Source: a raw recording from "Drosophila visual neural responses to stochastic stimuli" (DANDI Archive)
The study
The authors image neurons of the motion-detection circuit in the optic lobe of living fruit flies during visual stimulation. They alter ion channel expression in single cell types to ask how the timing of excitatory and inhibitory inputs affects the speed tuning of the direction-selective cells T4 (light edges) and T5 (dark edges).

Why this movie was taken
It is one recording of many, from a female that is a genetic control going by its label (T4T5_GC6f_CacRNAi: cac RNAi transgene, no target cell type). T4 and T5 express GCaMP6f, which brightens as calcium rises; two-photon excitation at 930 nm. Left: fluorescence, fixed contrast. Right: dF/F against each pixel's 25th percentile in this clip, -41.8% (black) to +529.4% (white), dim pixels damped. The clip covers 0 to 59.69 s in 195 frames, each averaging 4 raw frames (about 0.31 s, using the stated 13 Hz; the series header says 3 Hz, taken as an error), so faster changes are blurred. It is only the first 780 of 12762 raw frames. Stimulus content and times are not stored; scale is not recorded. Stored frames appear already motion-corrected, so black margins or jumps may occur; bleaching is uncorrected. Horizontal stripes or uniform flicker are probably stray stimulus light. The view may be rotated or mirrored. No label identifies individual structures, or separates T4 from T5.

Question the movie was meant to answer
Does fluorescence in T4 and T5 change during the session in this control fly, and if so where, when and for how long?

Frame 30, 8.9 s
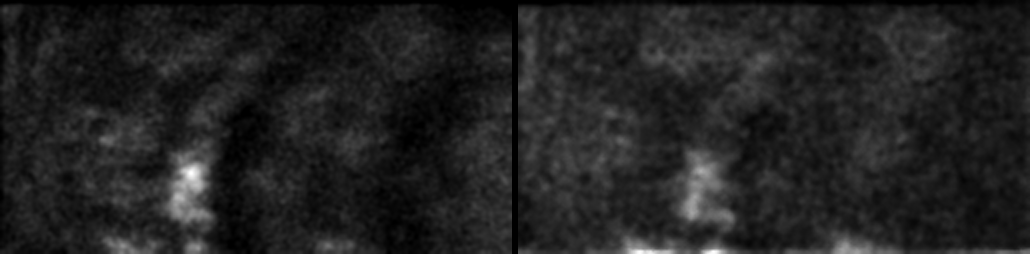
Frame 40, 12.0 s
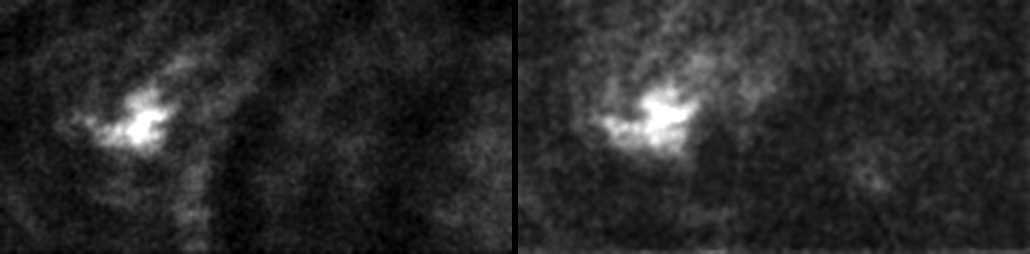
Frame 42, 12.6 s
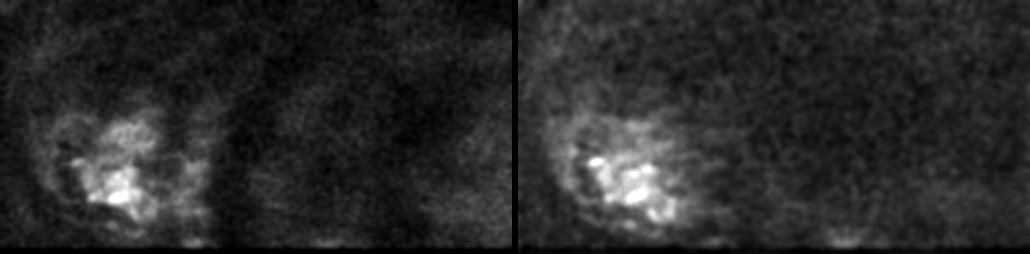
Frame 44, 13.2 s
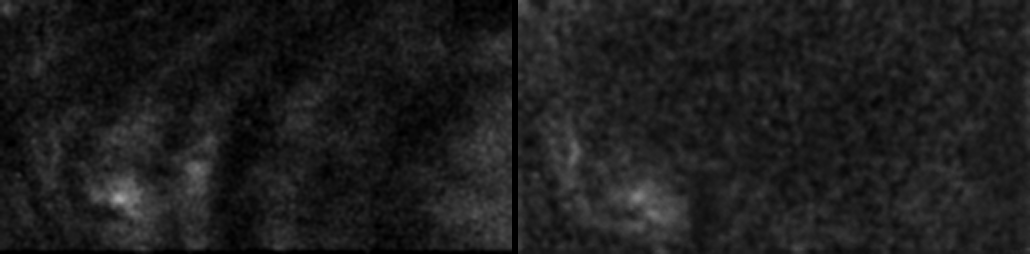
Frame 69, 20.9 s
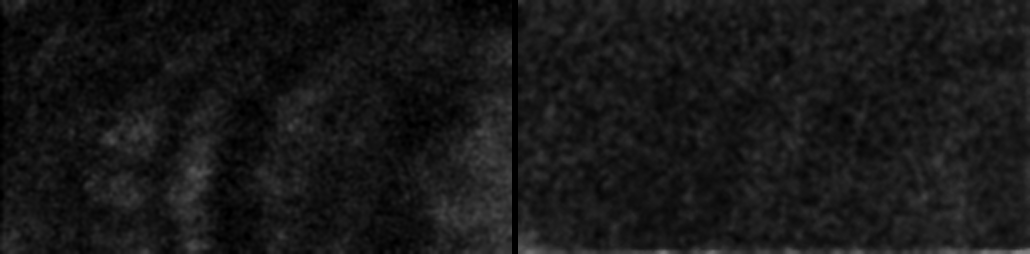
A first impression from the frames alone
A slow local prelude in the opposite layer precedes both sweeps that occur as the background rises. Seen: before the first sweep the inner band fires locally for about 2 s, then the outer layer carries the fast wave. Before the third, the outer layer fires locally for about 2 s with little drift, then the inner band carries the fast wave. The layer roles are exchanged, and the two sweeps with falling background show no such strong prelude. The fifth bout repeats the inner-band prelude. Inference: a second motion component, an edge entering the screen, or an opponent response to motion elsewhere could do this. One edge at constant speed does not obviously explain a slow phase followed by a fast phase in another layer.

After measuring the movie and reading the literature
Early opposite-layer glow before each light sweep
In this fly's motion-detecting cells, all three bouts that come with rising stray light begin with a slow local glow in cells tuned to the direction opposite to the main sweep; why is untested, but a faint reversed image of the moving stimulus reaching the eye is my leading guess.

The cause is untested: it needs the stimulus log, the rig geometry, or a half-screen mask, none of which was available. What can be judged is the event itself.

T4 and T5 axons end in layers that each prefer one direction of motion, so an edge crossing the eye should draw a travelling stripe along one layer. Space-time plots show two downward sweeps, strongest in the outer layer, and two upward sweeps, strongest in the inner band, at 94-109 display px/s.

The first reader's prelude is real in this fly: 3 of 3 rising-background bouts have it and 0 of 2 falling ones. Before the first sweep the lower inner band gains twice its baseline brightness for about 2.5 s; before the third bout the outer layer gains three times. The fifth bout repeats the first about 48 s later with nearly the same map (r=0.88). A 10 px shift changes these boxes by at most 9%; averaging over 0.31 s cannot make events of about 2 s, and they are present in fluorescence, not only in dF/F.

The brightest prelude spots prefer the direction opposite to the coming sweep, 3 of 3, but that test was post hoc, and the whole-field version was significant in 0 of 3. Drift against the sweep is measurable in 2 of 3. After the upward falling-background sweep a slow outer-layer event follows at 49-52 s, with an inner-band glow alongside.

All 5 other flies share the sweep timetable. Only 1 of 5 clearly repeats the first prelude, twice; one is ambiguous and three do not show it. Brief separable spots precede the third bout in 2 of 5; in the other three the sweep enters too early to tell. Of six judgeable spots in other flies, four favour the opposite layer, some weakly.

My leading inference, about 45%, is a dim reversed copy of the screen edge, visible only while the direct scene is dark: before a light edge and after a dark one. Against it, the only other fly with a clear prelude shows no after-dark event, and here the event is clear after one of two dark sweeps. A programmed second motion component, or the same edge seen off-axis, remain serious alternatives. No new neural pathway is required.

The source paper could not be opened; the record does not mention the event. The nearest paper opened, PMC7864920, describes reflections producing opposing motion in zebrafish tanks. What remains new is a description in one fly, of low interest unless the stimulus log rules out stray or programmed motion. 'Artefact' is therefore a judgement about the stimulus, not a proof; the calcium response itself appears real.

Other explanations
1. A programmed second motion component or opposite motion elsewhere on a wide screen (about 23%). For: locked to the 48 s sequence. Against: not detected before L1 in 3 of 5 other flies sharing the timetable, though receptive-field position could explain that. Test needed: stimulus log.

2. The same edge seen off-axis, or entering at the screen border, where local retinal direction differs (about 15%). For: stray light starts rising near 8 s, over 3 s before the sweep. Against: the spots lie in tissue that the sweep later crosses. Test needed: receptive-field map.

3. Non-directional response to brightening (about 8%). For: diffuse weak activation at 8-9 s. Against: discrete spots, different for L1 and L2, and decay by 11 s while the corner background stays high. Test needed: full-field flash.

4. Neural opponent or cross-eye excitation (about 5%). Not required by the data; nothing I opened shows it. Test needed: cover one eye or half the screen.

5. Tissue movement, focus or processing artefact (about 4%). Against: ±10 px bound and r=0.88 repeat. Axial movement unmeasured.

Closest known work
Nearest opened: PMC7864920 (passages), stimulus artefacts in zebrafish imaging. Same: mirrored reflections make 'visible opposing vertical directions' with loss of direction-selective responses. Differs: water container, zebrafish, vertical whole-field motion, no temporal prelude, no layers. Left as new: only the description of a timed opposite-layer prelude in one fly's T4/T5 recording; the cause is not established.

PMC5047565 (opened in part): T4/T5 terminals respond in direction-specific lobula plate layers. Differs: gratings; no precursor in the part read.

PMC13211874 (passages): blocking C2/C3 raises T4 flash and null-direction responses. Differs: no slow opposite-layer prelude in the passages read.

PMC5582866 (abstract only): preferred-direction enhancement and null suppression. Background only.

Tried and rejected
- Tissue displacement in the plane: at most 9% change for ±10 px.
- Early background rise as the cause of fly differences: low-percentile background rises early in main, other5 and other6 (8.0-8.9 s, against 10.2-11.4 s), but the main movie's corner rises more slowly, so diffuse calcium contaminates it. Not used.
- Whole-field direction test: not significant for any prelude; wrong sign after D1 and D2. The peak-spot test was post hoc.
- Withdrawn from my first draft: a strong L2 prelude in other6, and support from an other4 L2 spot. On the space-time plots both fall when the sweep itself enters the field, so their direction indices (+0.62, +0.81) are not evidence.
- Also withdrawn: that drift opposes the sweep in every main-movie case. It is measurable in 2 of 3.
- Not run: leave-one-bout-out direction maps, axial movement, full 12762-frame recording, stimulus alignment.

